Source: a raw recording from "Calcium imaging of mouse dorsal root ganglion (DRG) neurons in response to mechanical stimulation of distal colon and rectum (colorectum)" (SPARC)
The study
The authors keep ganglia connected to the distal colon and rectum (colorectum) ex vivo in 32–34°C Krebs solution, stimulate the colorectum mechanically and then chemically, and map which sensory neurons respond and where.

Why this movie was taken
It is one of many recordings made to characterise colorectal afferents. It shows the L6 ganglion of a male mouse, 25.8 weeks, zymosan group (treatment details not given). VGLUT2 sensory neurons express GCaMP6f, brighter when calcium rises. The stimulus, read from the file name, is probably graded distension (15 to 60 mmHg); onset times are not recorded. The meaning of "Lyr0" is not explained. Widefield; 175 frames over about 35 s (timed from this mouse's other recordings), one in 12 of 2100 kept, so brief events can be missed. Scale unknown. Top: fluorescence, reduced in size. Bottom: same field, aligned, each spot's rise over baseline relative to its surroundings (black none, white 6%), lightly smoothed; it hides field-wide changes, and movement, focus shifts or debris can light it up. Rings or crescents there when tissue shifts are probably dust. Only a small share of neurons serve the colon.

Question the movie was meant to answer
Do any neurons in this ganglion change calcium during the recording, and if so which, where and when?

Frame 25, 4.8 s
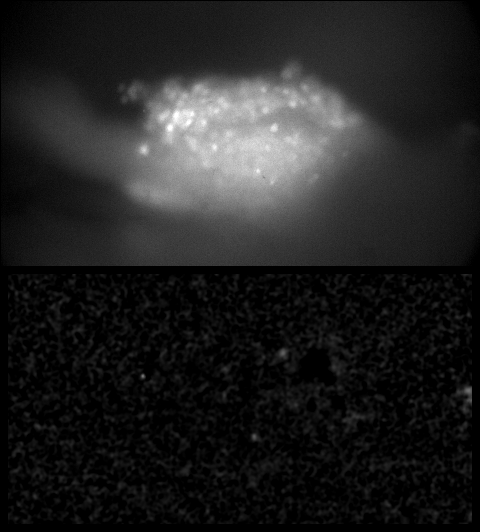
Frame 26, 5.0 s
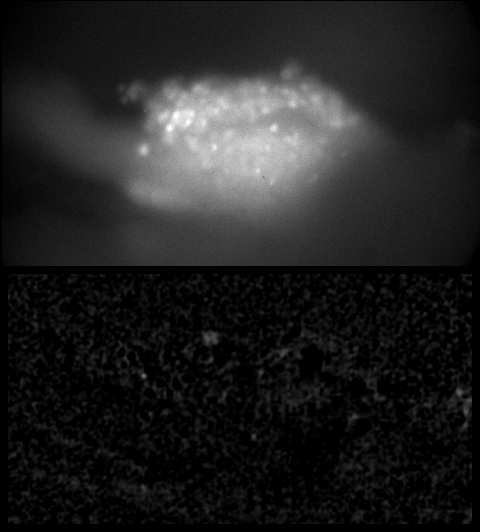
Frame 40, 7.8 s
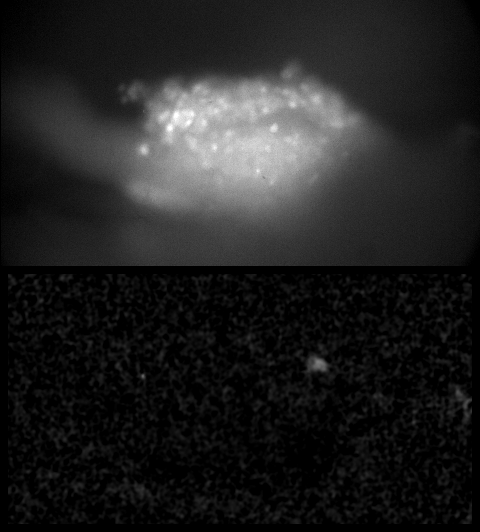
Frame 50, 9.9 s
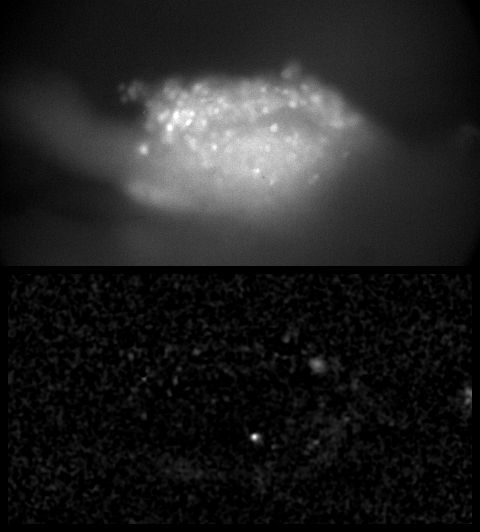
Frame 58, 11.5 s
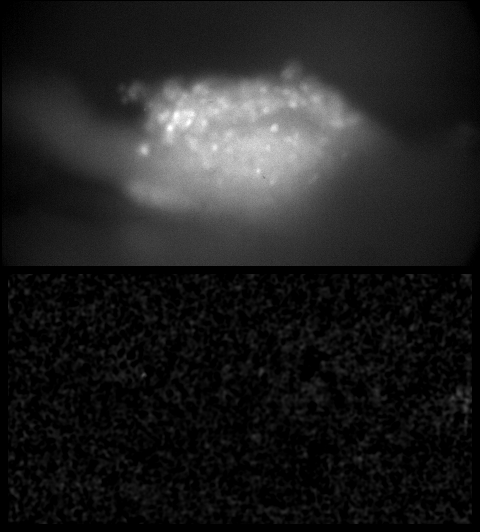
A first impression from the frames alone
Recruitment and response size grow over four equally timed drives, while visible movement artefacts do not. Seen: mainly the shoulder signal responds in episode 1, flank cells join in episode 2, and all five right-sided sites respond in episodes 3 and 4. By the summary's values, the touching cell rises about 3, 5, 12 and 20%. Rims in the left group and the dark flank are plain near 5.0 and 11.9 s but absent at 18.5 and 24.9 s, when the neurons respond most. Growing movement therefore explains the growth poorly. Known: higher pressure recruits higher-threshold visceral afferents. Inference: with rests of only about 1.6 s in a zymosan-group mouse, wind-up or sensitisation by repetition could give the same staircase, because pressure and order are confounded.

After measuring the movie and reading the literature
Some gut nerve cells grow, others plateau
In a mouse ganglion still attached to the colon, five spots responded to four successive 5-second drives, but only two of the five grew steadily and neither did so in a second run, which fits cells with different pressure ranges better than a general build-up by repetition.

The decisive test, pressures out of order or one pressure repeated, cannot be run: there is no pressure log. What can be counted narrows the finding. Five right-sided sites respond to four drives of about 5 s with 1.6 s rests, but only 2 of 5 grow over all four, and 0 of 5 do so in the second run of the same ganglion.

In the main movie the touching cell rises 3.2, 4.8, 8.9 and 12.6% and the outer cell 0.9, 4.5, 5.3 and 8.0%. Both flank cells plateau from the second drive; the shoulder declines slightly. Recruitment is modest: 4, 5, 5 and 5 of 5 sites exceed 95 comparison cells, and the weak first responses of the touching and flank cells lie close to local drift.

Movement is an unlikely source. Comparison cells change by less than 0.8% and misalignment does not increase. Two results pull the other way: removing drive-locked tissue-wide light nearly abolishes growth from drive 3 to 4, and levels in the rests creep upward, which may be drift or leftover calcium. Keeping one frame in 12, shrinking the image and aligning before deposit could miss brief peaks or blur neighbours. Blur from the shoulder cannot create the touching cell's growth, because the shoulder falls as that cell rises.

In Lyr1_1d the touching cell goes 6.9, 1.1, 4.5, 18.3%. Losing the response between drives 1 and 2 is the opposite of build-up, and also not a pure pressure code; adaptation or filling transients must contribute. A left cell answers drive 1 alone in both runs. Lyr3_2d, with no visible drive, gives 0 of 5 responses although the measure finds an active spot elsewhere.

The best explanation is stepped pressure acting on cells with different thresholds and working ranges. The laboratory lists 15, 30, 45 and 60 mmHg in 5 s steps, matching the timing. In a saline ganglion with the same timing, displacement grows across the drives, and of six hand-picked spots three grow while others fall or respond late. That is no proper control for zymosan, but such staircases are not confined to it.

PMC6513768, which I opened, reports this stimulus and threshold classes in 791 afferents; PMC7991386 adds 456 and warns that large transients do not measure activity. Little is left as new: one ganglion, five sites. The cause remains inferred.

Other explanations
1. Sensitisation by repetition, as main cause (about 8%). For: order and pressure confounded; gap level of the touching cell climbs from -2.9 to +1.0. Against: 3 of 5 sites plateau or decline; in Lyr1_1d touching falls 6.9 to 1.1% and outer 9.1 to -0.6% from drive 1 to 2 after an equally short rest; touching decays within drives 3 and 4 (early/late 6.4/3.4, 11.7/4.9). Wind-up proper is spinal (established knowledge).
2. Leftover calcium or slow drift (about 5%). For: rising gap levels. Against: amplitudes are measured from each gap, and still rise for the touching cell.
3. Movement or focus (about 5%). Against: 95 comparison cells below 0.8%, mismatch not growing. For: 2-3% field changes locked to the drives; step 3-to-4 growth shrinks after component removal.
4. Adaptation and filling or contraction transients (about 7% as main cause; likely contributing): left cell, drive 1 in Lyr1_1d. Untested.
Non-linear GCaMP6f may exaggerate the 3-to-20% ratio under any of these.

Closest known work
PMC6513768 (opened): nearest. Same laboratory and preparation; 791 afferents in L5-S1; 15, 30, 45, 60 mmHg, 5 s steps; threshold classes; Figure 3B caption shows responses to graded distension. Differs: no zymosan, classes rather than amplitude per step. Left as new: only a description of five sites in one ganglion, including cells that answer the first drive and skip the next; not enough for a claim.
PMC7991386 (opened): 456 afferents, same steps and classes; warns amplitude is unreliable.
Not opened, openings only: PMC6971316, PMC9543404 (sensitised colonic afferents), PMC3477568 (zymosan behaviour). None shown there reports build-up over four 5 s steps.

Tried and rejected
Amplitude from the difference panel: clips at 6%. Removing tissue-wide components as a clean motion correction: they are drive-locked and also cancel flank responses in drive 4, so not decisive, but the shrunken 3-to-4 growth is reported. Displacement in the main file as pressure proxy: apparently pre-aligned. Single null threshold in Lyr1_1d: its 116 comparison cells include values up to 7.1%, so both thresholds are given. 20200630 as saline comparison: movement. Zymosan versus saline: not possible, one usable ganglion each and different segments. My earlier statements that traces return close to baseline in each gap, and that recruitment was plainly confirmed, are withdrawn. First registration script failed and was rerun.

